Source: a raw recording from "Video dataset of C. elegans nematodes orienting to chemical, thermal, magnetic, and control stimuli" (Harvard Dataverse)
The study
Groups of wild-type adult C. elegans were filmed on agar in chemical, thermal, magnetic and control conditions to compare their migration strategies; worm centroids were tracked from the movies.

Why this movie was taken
It is one of many assays, an internal control for magnetotaxis in which coils cancel the Earth's magnetic field in the arena. Nominally 20-30 day-1 N2 adults were placed together in a droplet at the centre of a 10 cm square of agar; they can crawl away only once it is absorbed, at an unrecorded time. Single greyscale USB-microscope view without markers; worms are small bright curves that merge when clumped and may leave or re-enter the view. Only the central ~36 mm is seen, roughly 56 µm/pixel (inferred). 360 frames, 5 s apart, about 30 min (inferred; no timestamps). Body undulations are not resolved. Assays were randomly rotated. Background subtraction and dimming of static features also dim worms that stay put and leave dark halos around clumps. Fixed dark spots, crosses or specks are taken to be plate features, reflections or pen marks of unknown meaning.

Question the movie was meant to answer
How do worms move and distribute over time from the release point when the magnetic field is cancelled, and is there any directional preference?

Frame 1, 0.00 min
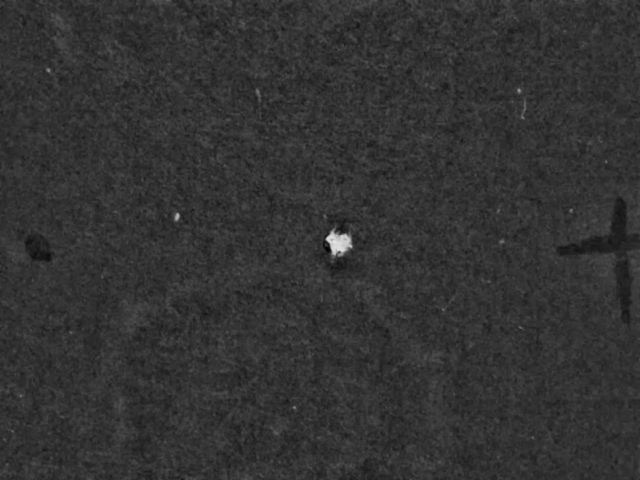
The system is a group of adult *C. elegans*, each about 1 mm long, placed together on bare agar. Each worm crawls by sending dorsoventral bends down its body, as motor neurons alternately contract muscle on the two sides. Sensory neurons, many with endings in the head, bias when the worm reverses, turns or curves its path. In other work, worms just taken off food search locally with frequent reorientations, then make longer, straighter runs over tens of minutes. With the Earth's field cancelled, magnetic input should be missing, so the test is whether the worms spread evenly or still drift one way because of other cues, their neighbours or chance.

At this moment the population is still held at the release point. The worms form one dense clump about 1.5 mm across, little more than a body length, with ragged edges where heads or tails probably project. Surface tension in the remaining droplet probably confines them, letting them thrash but not gain traction; worms tangled on already drained agar could look the same. The surrounding agar is nearly empty. A few faint curves far from the clump, one roughly worm-length, could be early escapers or marks on the plate, and only movement will tell. No directional preference can be read yet.

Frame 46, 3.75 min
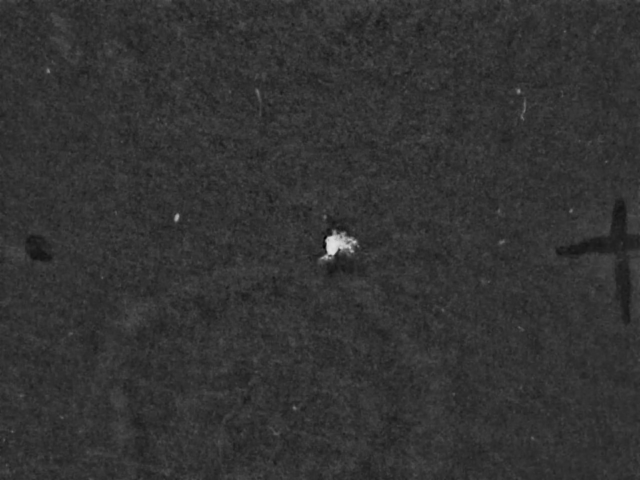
The worms are starting to loosen from the release point, but they have not dispersed. For about the first 1.7 min they stay packed, with only slender body parts reaching out. One worm-sized body then stands clear on one flank from about 1.8 to 3.6 min, making little net progress, and by 3.2-3.5 min another lies clear on the opposite side. Neither goes beyond about 2 mm, or two body lengths, from the centre. By now most are again in one mass, compact on one side and frayed into partly resolved bodies on the other, so these early sorties were largely undone.

The droplet is probably draining unevenly, giving worms at its edge traction while residual liquid still draws bodies together by capillarity. A body that stands clear for nearly two minutes is not being pulled straight back, so frequent reversals, typical of worms just off food, could also be at work. Social aggregation is less likely, since N2 is known to aggregate weakly.

The distant faint curves have not moved, so they are probably plate marks, not escapers. Sorties on several sides show no consistent direction yet.

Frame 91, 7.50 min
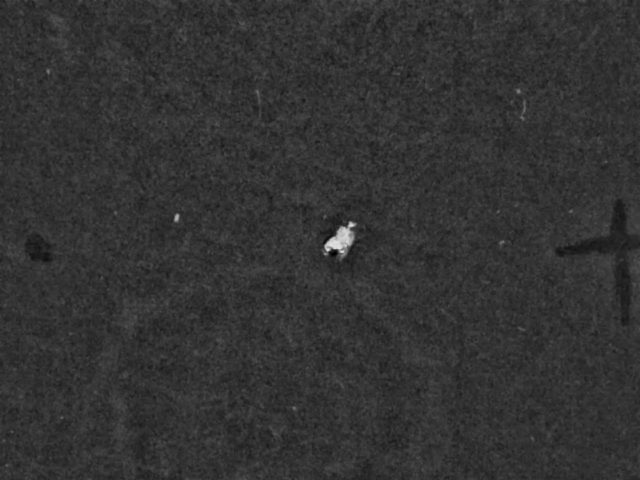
The worms remain trapped together at the release point, but they are active: the group keeps changing shape without any lasting release. They first draw into a rounder mass. From about 5.4 to 5.7 min one slender body stands just clear on one flank while others project on the opposite side, so the bodies together span nearly 3 mm, and by about 5.8 min it is back in the mass. The mass then lengthens along a different, oblique axis, and now one short projection, probably a head or tail, sticks out at its end.

This favours capillary trapping over reversals as the main restraint. A freely crawling adult typically covers 0.1-0.2 mm per second, so independent reversals should by now have let some worms escape. The irregular outline suggests a thin film clinging to the bodies, rather than a round droplet. The dark pocket beside the clump may be ground just vacated, or only background subtraction.

The stretching axis keeps turning, so it gives no evidence of a preferred heading.

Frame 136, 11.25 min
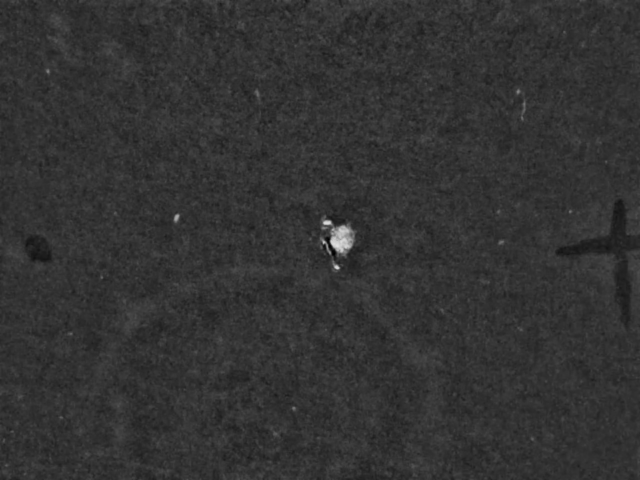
The worms are still held at the release point, but the group now looks less tightly bound. It first broadens, and by about 9.3 min short projections, probably heads and tails, reach out on several sides. From 10 min worm-sized bodies briefly come clear, mostly on one flank: at 10.1-10.25, 10.4 and 10.75 min one stands 1.4-1.7 mm from the centre, and each is back in the mass within seconds. The rest then draw into a compact disc about 1.3 mm across, with slender pieces along that flank, one strand reaching about 1.5 mm from the disc's middle. The strand is longer than one adult, so it may be two worms end to end, or a worm plus a wet edge catching light.

Continued draining probably explains both changes: capillarity gathers the main group into the remaining liquid, while worms on the drier flank begin to gain traction. The quick recaptures fit a film still reaching a body length or so around the group. The dark strip between disc and strand may be exposed agar or a subtraction artefact.

Nobody has got farther than about 2 mm, and sorties favouring one flank for about a minute more likely reflect where the film thins than a chosen heading.

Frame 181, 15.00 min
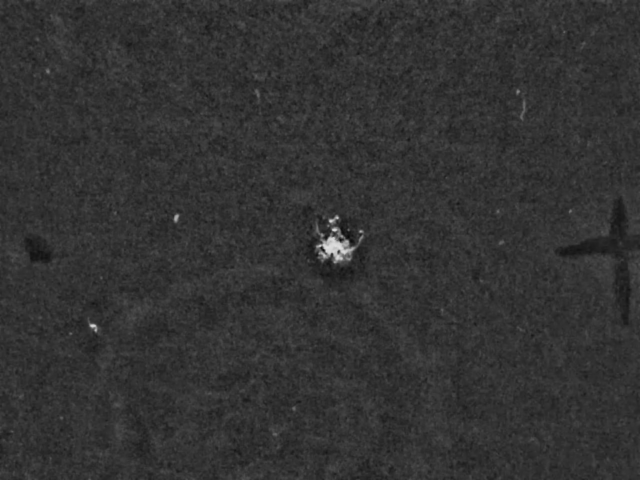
The first worms have now broken free, while most remain bound at the release point. The mass loses its compact disc shape and one slender body stands clear by 13.0 min. By 13.75 min two worms, or very small groups, are about 5 mm out on headings some 75° apart. One runs at roughly 0.2 mm/s for nearly a minute, so its motor circuit drives vigorous crawling once its body grips the agar. This supports the idea that liquid, not poor motility, held the group. Almost 16 mm out at 14.7 min, it backs up more than 1 mm within 5 s, a reversal, and then hovers there, about 14 mm away.

The other stalls nearly 5 mm out until 14.25 min, then turns round, crawls inward at about 0.13 mm/s and rejoins the clump by 14.7 min. It crossed open agar to get back, so turning back, and not only capillary hold, can undo an escape.

The clump now extends worm-like bodies on opposite sides, probably because the film is thinning. One long run cannot establish a directional preference.

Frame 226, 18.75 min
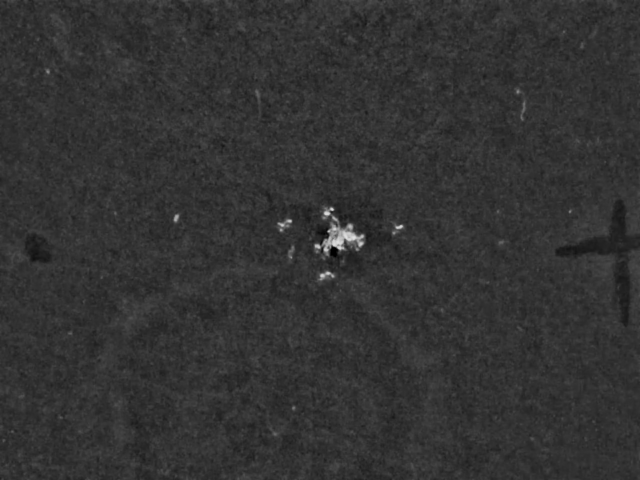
The release point is now shedding worms steadily, because the liquid film is probably breaking up and letting more bodies grip the agar. The group first contracts again, with one slender worm just outside it. From 16.25 min it opens into branching strands, and by 18.75 min about four worms or small groups lie clear of it on several sides, mostly 2-4 mm away. A core is still bound, so escape is piecemeal, as expected if each worm must break its own capillary hold.

The first runner resumes at about 0.2 mm/s, covering about 9 mm in 40 s and leaving the view by 15.8 min. A second worm breaks away around 15.7 min, swings round the group to about 6 mm out, lingers there for nearly a minute, then curves back to about 3 mm, where it meets another worm. A looping path that ends near its start is what local search produces. A worm, perhaps the first runner, also enters the view at 17.2 min, sweeps past at a similar pace and leaves again by about 18.2 min.

The distant sightings favoured one side, yet the latest escapers surround the group. With so few worms, this shows no directional preference.

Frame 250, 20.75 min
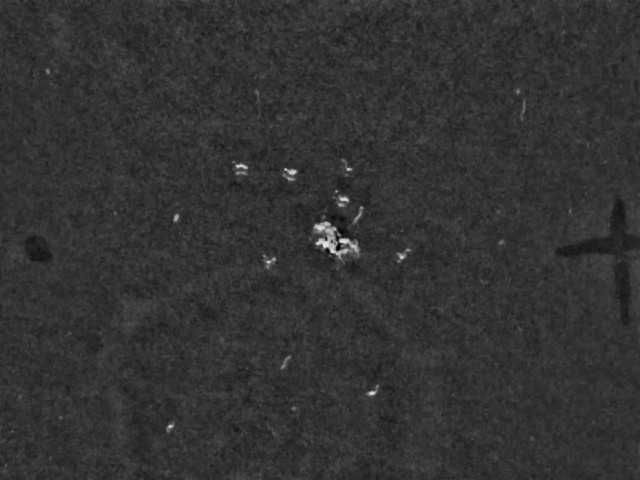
The population is now dispersing in earnest: about ten worms or small groups lie outside the release point, up from roughly four two minutes ago. The remaining liquid is probably too thin to hold many bodies, so more worms crawl under their own motor control.

Their paths are not uniform. One worm starts near the group, nearly stalls around 19.5 min, then runs at about 0.15-0.17 mm/s to roughly 14 mm out. Another curves back beneath the group before heading outward, and a third reaches about 9 mm, then appears to return to about 4 mm. These tracks rest on matching worms between sightings. Runs broken by pauses and turns fit the local search expected of worms just off food, and support the earlier guess that some loop back.

A core remains. It splits into strands, then looks fuller by 20.75 min as nearby worms disappear, so some may have rejoined.

Escapers lie on most sides. The farthest are on one side and more of the nearer ones opposite, which is too few worms to show a preference.

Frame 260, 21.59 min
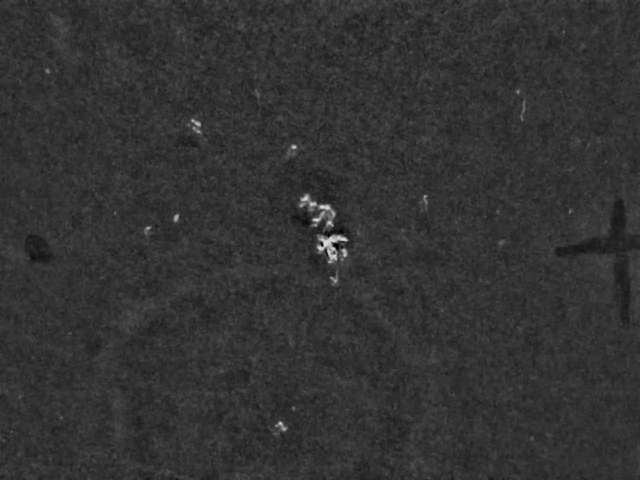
The group at the release point is splitting in two while the free worms keep dispersing. Three worms nearest the group first merge back into it. The group then stretches into a chain, and by about 21.4 min several bodies lie in a second cluster roughly 2 mm from the core, nearly separated from it. A narrowing film bridge could explain this, with worms that pull together still held by shared liquid. Another slender worm reaches out on the opposite side.

Free worms use different modes. One crawls outward at almost 0.2 mm/s, then curves sharply without slowing much. Another also nears 0.2 mm/s before leaving the view, while a third makes little net progress and shifts heading. These differences suggest individual steering and turning decisions on the same agar.

Only about five clearly separate worms remain, but that is not a halt in dispersal: two left the view and others rejoined the group. Both exits were on the same side, yet the remaining worms head several ways, so no preference is supported.

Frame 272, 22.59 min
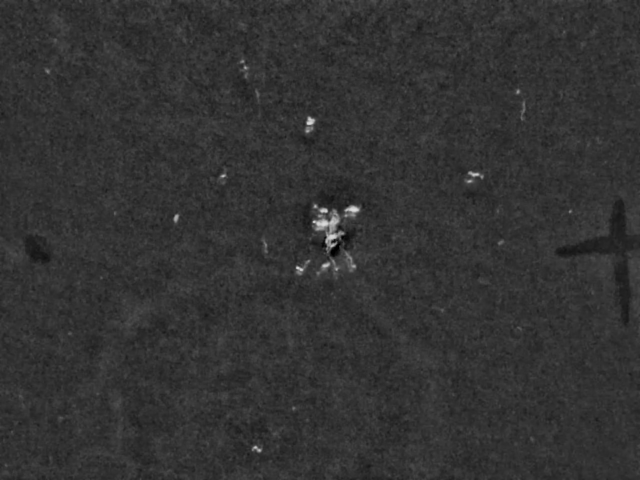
The release point changes from a chain into a loose, many-armed group as worms there keep shifting. The apparent split noted earlier did not hold: by 21.9 min most of the second cluster is back at the core, while one worm carries on outward. From 22.1 min bodies reach out on several sides, and by 22.6 min the group spans nearly 4 mm with a few worms at its edge almost clear. Probably the film now holds bodies only briefly, so they detach and are recaptured.

Free worms mostly steer and turn rather than run straight. The one farthest from the group curves through a U-turn. Two others head one way, then back within about 10 s, which suggests reversals, though body posture is not resolved. Another pauses, then runs at up to 0.14 mm/s. This supports local search, and turns in different directions show no shared heading.

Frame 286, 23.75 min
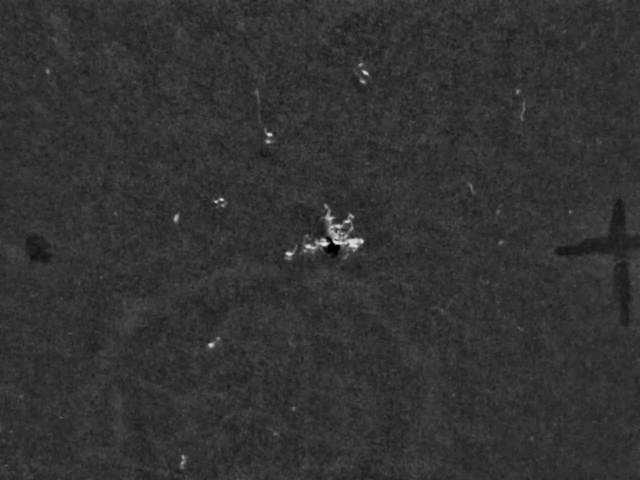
The release point is still capturing as well as releasing worms, while those on open agar mostly turn back or loop. By 23.0 min the edge worms that looked almost clear draw into an arc around the core, and most are gathered in by 23.2 min. One or two bodies then separate on the opposite flank and merge back by 23.6 min. Now the group branches again, with one worm about 2.3 mm out. Repeated recapture fits a patchy residual film, although crawling worms meeting and crossing would look similar.

Only one worm clearly leaves, reaching about 9 mm out. Another crawls at about 0.15 mm/s toward the group, curves round beside it and ends within 2 mm of where it began: much motion, little displacement, as in local search. A third stalls, then heads inward at about 0.09 mm/s, while a fourth arcs outward. A fifth hardly moves; its fading probably reflects how its body lies to the light, since moving worms fade in the same way.

Opposing headings and curved tracks still give no sign of a shared preference.

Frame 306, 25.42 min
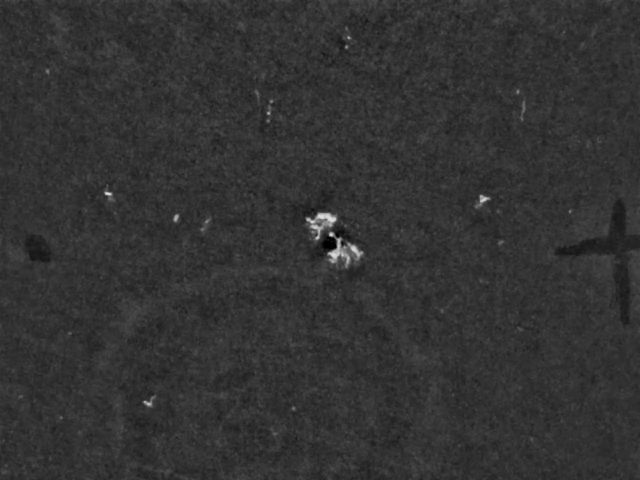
Several free worms now switch from dwelling to running, while the release point gathers, then divides again. One worm stays near the same spot until about 24.8 min, then heads outward at roughly 0.13 mm/s. Another pauses for over a minute before resuming outward, and a third, formerly faint, brightens but barely travels, as expected if it only turned its body relative to the light. Such shifts from dwelling to running probably reflect internal changes in the circuits setting reversal and turning rates, though randomly timed turns could look the same. Running is not yet straight: one worm crawls outward, doubles back near 24.6 min and veers onto a new heading, travelling about 14 mm for 6 mm of displacement.

The group contracts into one mass by 24.3 min, then fans out. One worm breaks away at about 0.2 mm/s, reaching 7 mm. The rest now form two clusters about 2 mm apart, possibly a temporary split like the earlier one.

A worm leaves the view. Four of six free worms lie on one half of the arena, too few, with paths too winding, to show a preference.

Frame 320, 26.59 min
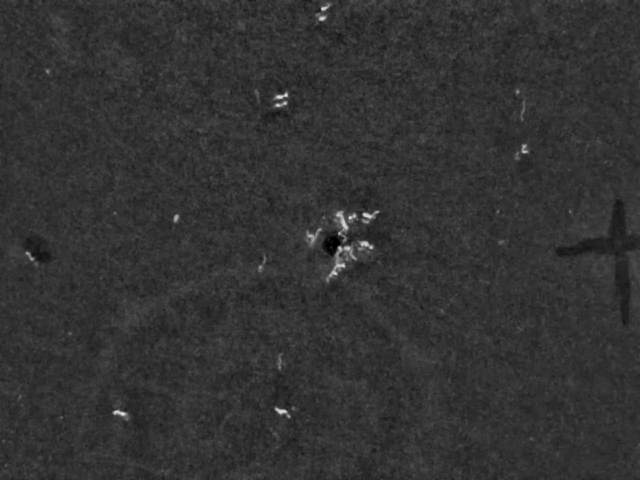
The release point is losing its dense core, probably because too little liquid remains to pull the bodies together. The two clusters rejoin in an arc by 25.8 min, so that split was also temporary, but the arc then opens into several strands around a dark centre. Since this darkness stays fixed while worms move around it, it is probably mainly a subtraction ghost of the former clump.

Two worms break free. One stalls about 4 mm out; the other detaches around 26.0 min and soon crawls at nearly 0.2 mm/s. An earlier escaper, already running at 0.2 mm/s or more, sweeps partway round the group, pauses near 26.1 min, then heads outward.

Elsewhere, one worm doubles back before running outward, another makes a U-turn, and a third dwells near the edge of view. Neighbours in different states at once suggest individual decisions rather than a common cue.

About eight free worms lie on several sides. The new departures share a side, but two cannot show a preference.

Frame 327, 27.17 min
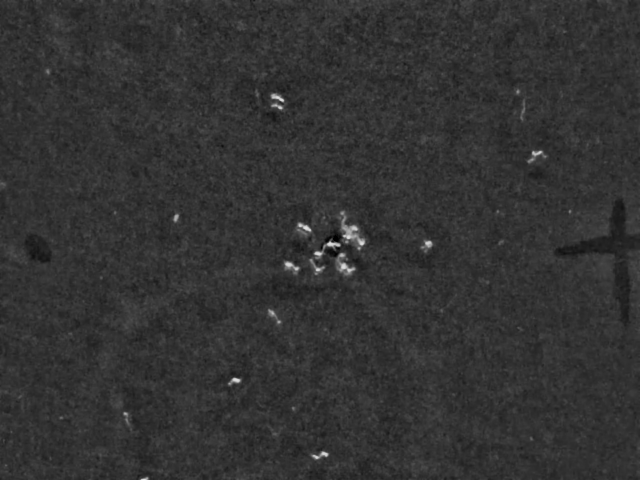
The release group is now breaking into separate worms and small knots, rather than splitting in two, probably because the shared film is nearly gone. By 27.2 min about five pieces ring the old centre across some 4 mm. One worm tears off at about 0.15 mm/s, then stalls 5 mm out for the last 10 s. Another pulls clear more slowly on the opposite flank. A third starts outward, then drops back toward the group. Worms also cross the central dark patch, so it is no barrier, supporting the ghost reading.

One free worm heads outward until about 26.8 min, backs up about 1 mm, then runs sideways at roughly 0.2 mm/s. This fits a reversal followed by a sharp turn, a pairing known from local search. A neighbour passes the group steadily at about 0.09 mm/s, while others dwell.

Two worms leave the view across different sides and another appears at a third, so there is still no shared direction.

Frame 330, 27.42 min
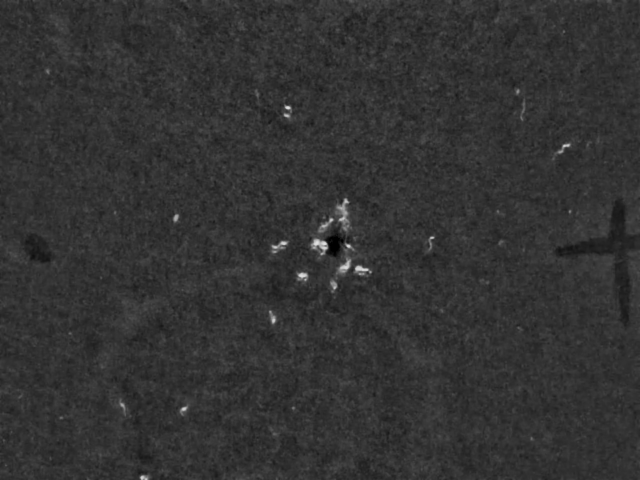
The worms at the release point keep separating into individuals, but many still turn back, so mobility is rising faster than net escape. The mass on one flank thins into a loose strand reaching outward, and a neighbouring worm pulls away at about 0.12 mm/s. Two others at the edge move off and partly retrace their paths. This suggests that reversals, as well as leftover liquid, now keep worms nearby.

The worm that stalled about 5 mm out changes from a compact knot to a slender curve within 5 s, then stays put. It had probably coiled in a deep, omega-like turn and reopened, though posture is barely resolved.

On open agar, one worm runs at about 0.2 mm/s and another leaves the view equally fast. One creeps about 0.7 mm, then backs up to its starting point, while another stays motionless. The two fast runners share a side, but a third worm crawls outward on the opposite side at about 0.1 mm/s, so no common heading is supported.

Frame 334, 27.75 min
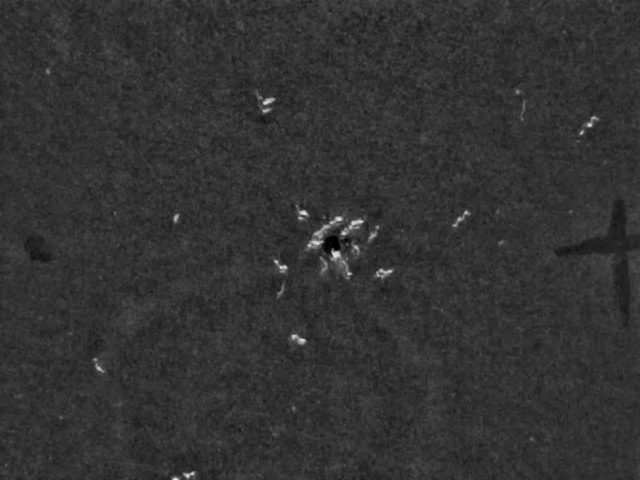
The release point briefly gathers its worms, then opens into more separate bodies than before, probably because the remaining film holds each one only weakly. The outward strand and neighbouring bodies fold into an arc beside the old centre by 27.6 min, so that reach was not an escape. Within 10 s the arc spreads into about eight slender bodies, one pulling clear at roughly 0.14 mm/s. Worms again cross the dark patch, as expected of a subtraction ghost.

The worm thought to have reopened from a coil now crawls outward, unevenly at first but approaching 0.2 mm/s. This supports a completed turn, although its body bends are unresolved. Another bends sharply, barely travels for 10 s, then runs on a new heading at about 0.17 mm/s, also consistent with reorientation.

Elsewhere, one worm crawls steadily at about 0.13 mm/s while others creep at half that. About ten worms are free on several sides, moving in different directions, so dispersal still shows no shared heading.

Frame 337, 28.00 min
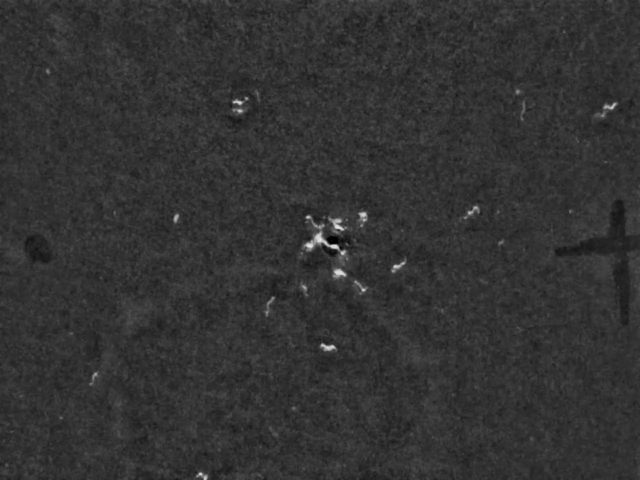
The release point partly regathers and reopens again, because its worms are still held only loosely, while those already on open agar keep crawling independently. By 27.9 min, bodies on one flank draw together beside the old centre, including a worm that had stood just off the group. They then fan into a branched, X-like cluster, with a strand again lying across the dark patch. On the opposite flank, one body slips clear by 27.8 min, and by 28.0 min two lie there. Which one left first is unclear.

Net escape remains modest because much of the free movement is sideways. One worm skirts the group at about 0.13 mm/s and another, farther out, passes beneath it at a similar pace, while a third edges outward at only 0.07 mm/s. A distant worm changes posture almost on the spot for 10 s, then moves off at roughly 0.14 mm/s, consistent with a pause and reorientation.

Outward worms lie on several sides and headings diverge, so no shared direction emerges.

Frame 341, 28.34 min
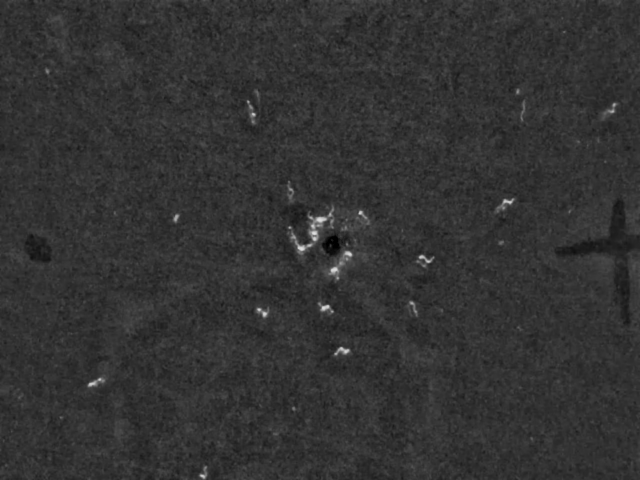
The release point is emptying from its middle outward, probably because its worms now grip the agar individually and share little liquid. The strand clears the dark patch by about 28.2 min, leaving a crescent of worms touching end to end on one flank and two small bodies opposite. One worm leaves beyond the crescent at roughly 0.13 mm/s, then stalls nearly 4 mm out in a loop, perhaps starting a sharp turn. Of the two bodies seen opposite earlier, one runs outward at about 0.16 mm/s while the other probably drops back.

Many free worms spend movement on reorienting, consistent with local search. One slows, then backs up slightly, and another enters the view and reverses out at nearly 0.2 mm/s. Three others change posture almost on the spot. Two crawl steadily outward at only 0.07-0.1 mm/s.

Three outward worms share a side, but these few headings amid frequent turns do not establish a preference.

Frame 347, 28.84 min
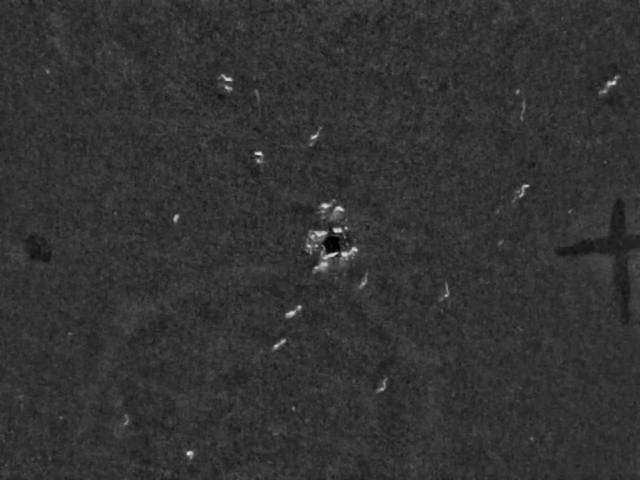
The release point loses two more worms but draws most of the others back, so the hollowing noted earlier was not a lasting departure. The crescent breaks up by 28.5 min, and one worm leaves its outer end at about 0.17 mm/s. The worm that had stalled in a loop nearby resumes outward at about 0.11 mm/s. Bodies cross the dark patch, then by 28.7-28.8 min the rest surround it in a loose ring, and a lone worm on the opposite flank rejoins. Leftover moisture, reversals or contact between worms could each cause this regathering; the central gap may be exaggerated by subtraction.

About twelve worms are free, and many are still steering locally. Two pass below the group in opposite directions, another skirts it, and a distant one heads inward, then curves outward. By contrast, one runs outward at about 0.16 mm/s.

The two new departures share a side, but the faster runner leaves roughly opposite, so no common heading emerges.

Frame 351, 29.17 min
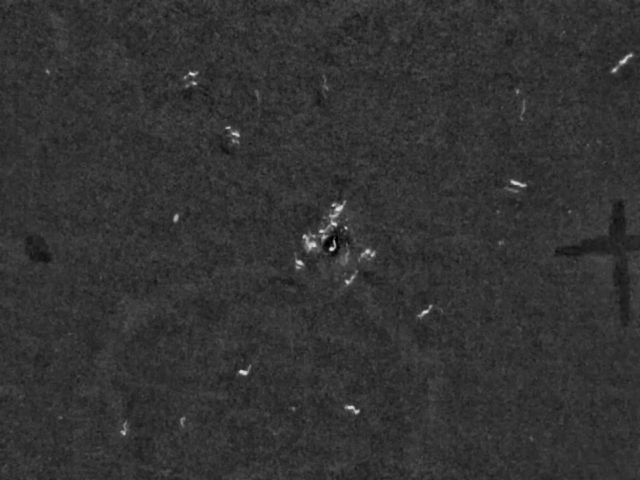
The release point opens out again, because the regathered worms are only loosely held, but most of its loosened bodies stay within about 3 mm. The ring breaks into a strand of touching bodies, a compact knot and looser worms. One body slips clear by 29.0 min, then stalls about 2 mm out. Another just outside halts and shifts sideways. A worm that had been several millimetres away returns to the edge, speeding up from about 0.06 to 0.2 mm/s. Because it crosses open agar under its own power, active turning back, and not only leftover liquid, helps keep the group populated. A worm also enters the dark patch again.

Elsewhere, five free worms crawl outward on three sides at roughly 0.07-0.14 mm/s, steadier than the earlier looping. A distant one comes back inward at 0.1 mm/s, another advances about 1 mm then backs up slightly, and a third changes posture almost in place. Running and reorienting therefore still coexist, and the diverging headings give no shared direction.

